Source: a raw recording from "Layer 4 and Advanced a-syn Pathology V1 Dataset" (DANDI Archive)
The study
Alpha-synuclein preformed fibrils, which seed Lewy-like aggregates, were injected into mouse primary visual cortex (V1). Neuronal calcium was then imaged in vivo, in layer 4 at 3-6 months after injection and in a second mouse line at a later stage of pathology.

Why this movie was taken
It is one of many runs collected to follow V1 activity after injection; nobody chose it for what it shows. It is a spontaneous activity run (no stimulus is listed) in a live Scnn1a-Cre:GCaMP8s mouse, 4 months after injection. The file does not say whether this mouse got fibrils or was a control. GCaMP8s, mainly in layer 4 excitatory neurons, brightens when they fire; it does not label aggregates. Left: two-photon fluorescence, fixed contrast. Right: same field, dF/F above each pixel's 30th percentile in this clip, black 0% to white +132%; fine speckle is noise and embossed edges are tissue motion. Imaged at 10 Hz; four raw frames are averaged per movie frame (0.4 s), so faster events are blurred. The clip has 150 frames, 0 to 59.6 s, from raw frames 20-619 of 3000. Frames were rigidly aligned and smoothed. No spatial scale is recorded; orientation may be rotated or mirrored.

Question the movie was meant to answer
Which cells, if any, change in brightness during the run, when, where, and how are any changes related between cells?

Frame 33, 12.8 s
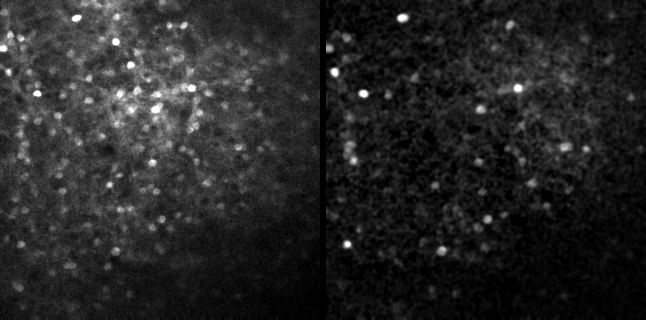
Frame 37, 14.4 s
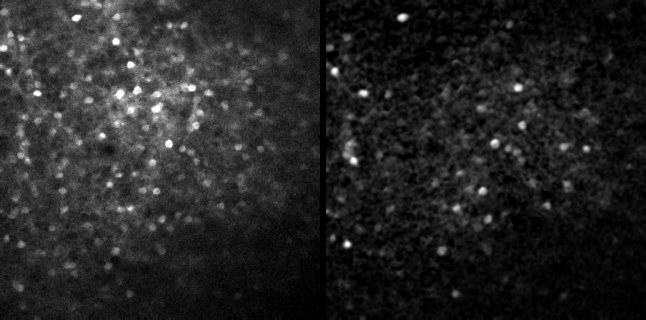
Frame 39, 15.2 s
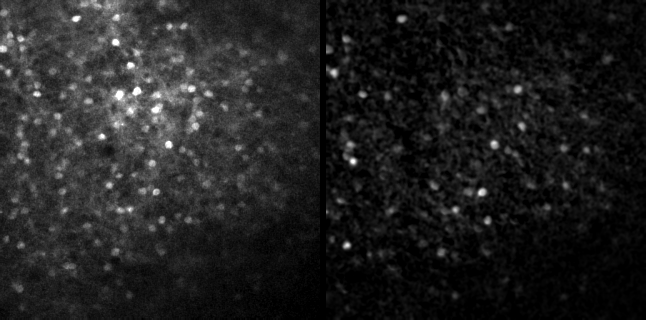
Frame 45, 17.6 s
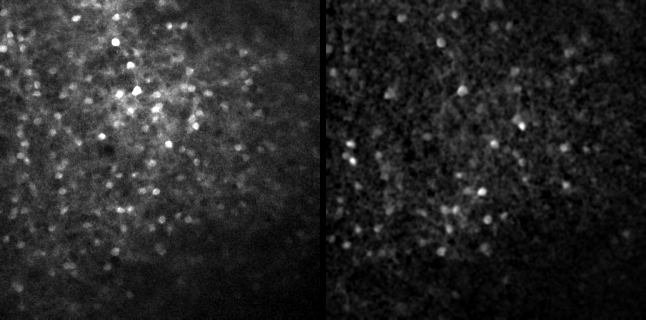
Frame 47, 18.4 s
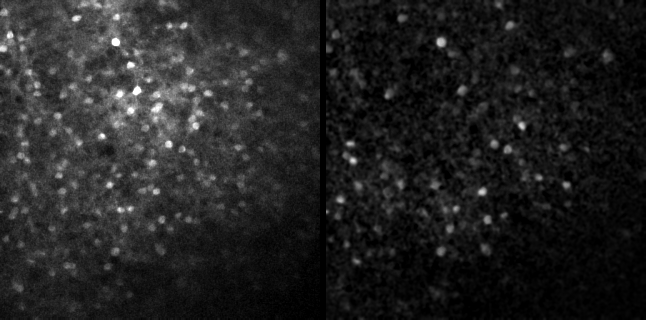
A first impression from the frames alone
Neurons that dominate the second half appear earlier as soma-sized dark holes in the dF/F. Seen: round patches darker than their surroundings appear near 12.8-13.6 s (touching-pair site and a spot left of centre), 18.4 s (the same left-of-centre spot) and 20.4-22.0 s (the soma outside the pair, and at 22.0 s a spot right of centre). By eye, all four coincide with somata that are bright later: left of centre at 32-38.8 s, the pair and its outer neighbour at 32-59.6 s, right of centre at 46-54.4 s. Established: dF/F here is measured from each pixel's 30th percentile, so a cell raised for most of the clip has a raised baseline and looks dark when truly quiet. Inference: these cells shifted from a low to a higher sustained level mid-clip. That could be a real turnover of the active ensemble, or slow movement in depth bringing them into focus. The notes treat the late period mainly as fewer active cells and do not describe cells with the opposite trend.

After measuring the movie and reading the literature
Late-active V1 cells look dark while quiet earlier
A few nerve cells that become active in the second half of this one-minute recording appear earlier as dark holes, mainly because the display compares each cell with its own level over the whole clip while the surrounding tissue was brighter early on; the holes mark quiet periods and, in most of these cells, not a lasting switch.

In a spontaneous run of layer 4 neurons in mouse V1, the first reader saw soma-sized dark holes early in the dF/F panel at cells that are bright later, and inferred a mid-clip shift to a sustained higher level.

Two tests went against parts of this, and two against my own first reading. Of five named somata, the right-of-centre one is not low early: it is quieter late, with its minimum at 40.4 s. The left-of-centre cell is active, not dark, at 12.8-13.6 s. Against me, the left pair cell never returns to its early median after 32 s, and the correlation between early darkness and later activity is built in by the baseline (observed 0.67, time-shuffled 0.72).

What is seen: the left pair cell and the outer cell are holes in 5 of 5 frames tested, the left cell in 3 of 5, the right pair cell separately in one. The first two are black in 69% and 77% of frames 31-56, against at most 15% at 250 non-soma sites. Of 27 somata above that limit, 26 are more active late, as the baseline arithmetic requires.

The processing of the raw data produces much of the visible effect. A whole-clip percentile lowers early quiet values in later-active cells, values below zero are clipped to black, and the background is 11-22 grey levels early but 2-7 late. Dividing out global brightness removes most of the contrast. It does not explain everything: a baseline from the first 60 frames leaves weaker holes. A one-minute excerpt cannot give these cells' true resting level.

A sustained step is not supported for most: 3 of 4 confirmed cells, and 8 of the 10 strongest risers, fall back to or below their early median late. For the left pair cell it stays open. Depth drift is unlikely but not excluded: slow lateral drift and small static changes are present, onsets are staggered, and no z-stack exists.

The population does change. Frames split at 30.4 s with strength 0.88 (shuffle maximum 0.58), against 0.43-0.48 in three other spontaneous runs. It is mainly loss: 22 of 324 cells fall strongly (shuffle 3-13), 7 rise (3-12), and risers alone are not coordinated beyond chance. The cause is untested; arousal is only an inference.

The nearest opened paper, PMC7815594, already describes negative dF/F from raised baselines; PMC6458908 describes opposing rate changes over tens of seconds. The record says nothing on this and no paper was found. One animal, one clip: low interest.

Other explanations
1. Sustained step to a higher level (reader's reading). About 5% for the group, about 30% for the left pair cell alone. FOR: left pair cell late minimum 153 vs early median 139. AGAINST: right pair, outer and left return to or below early medians; 8 of 10 risers do. A full 3000-frame baseline is needed and was not available.
2. Slow depth drift into focus. About 10%. FOR: slow lateral drift; masked low-activity pixels 0.984 across halves vs 0.990 and 0.992 within, a larger gap than in the same mouse's two other runs; weak split in quiet sites at 28.8 s (0.37, 95% limit 0.34); SD of floor change in quiet sites 0.041, the largest of six movies (others 0.027-0.032). AGAINST: returns to early level, staggered onsets, near-constant left pair width (SD 2.04-2.15 px), no lateral step at 30 s. The deciding test, a z-stack, does not exist here. Width was less steady in the outer (1.99-2.23) and the extra riser (177,241) (2.10-2.57, with a neighbour active), so width is weak evidence.
3. Coordinated replacement of one ensemble by another. About 15%. FOR: split survives removing fallers (0.69). AGAINST: risers not in excess, and not coordinated beyond chance; within halves the mean riser and faller traces do not anticorrelate (-0.10, -0.02).
4. Noise. <2% for left pair and outer; the left cell (0.35) lies within the top few percent of somata.
5. Global dimming or bleaching: does contribute to the visibility of the holes, but does not make single somata rise.

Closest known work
NEAREST: PMC7815594 (opened, passages): cells with a raised fluorescence baseline give negative dF/F when they go quiet. Same principle; differs in zebrafish data, inhibited tonic neurons and algorithm tests. What is left as new is only this instance: ordinary silence before later activity, exaggerated by an early bright surround; no new biology.
PMC6458908 (opened): rate changes over tens of seconds, a substantial share of neurons anticorrelated with the population, tied to arousal, citing V1 cells coupled positively and negatively to arousal. Differs: silicon-probe spikes, mainly frontal cortex, hours-long, with pupil.
PMC8376248 (opened, passages): V1 active set changes from minutes to weeks; layer 2/3, 5-min sessions.
PMC5030095 (opened, passages): locomotion effects in V1 layers 2/3 and 4.
PMC8643497 (opened, passages): fibril-seeded mice, layer 2/3 somatosensory cortex, more activity and synchrony; not this, and injection status here is unknown.
PMC7318612 (abstract only): axial motion artefacts.

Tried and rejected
- Spearman 0.52 between early blackness and late gain: rejected as independent evidence, because shuffled traces give the same or more.
- Re-basing to remove the holes: only partial.
- Following the same cells in the mouse's other runs: registration failed.
- Riser count as evidence of turnover: 5 of 340 or 324 (shuffle 4-14 or 5-16), 7 of 324 with slightly different windows (3-12); never in excess.
- Faller counts depend on the measure: 30 of 340 or 324 without median subtraction, 22 of 324 with it; both exceed chance.
- Spatial clustering of ten risers: p = 0.15.
- First dip count, 105 of 111 cells dipping late near 40 s, mostly global dimming; replaced by a median-subtracted count.
- Seeds for the right-of-centre and right pair cells first fell on neighbours; re-measured.
- Not possible: full 3000-frame baseline, z-stack, behaviour, injection status.

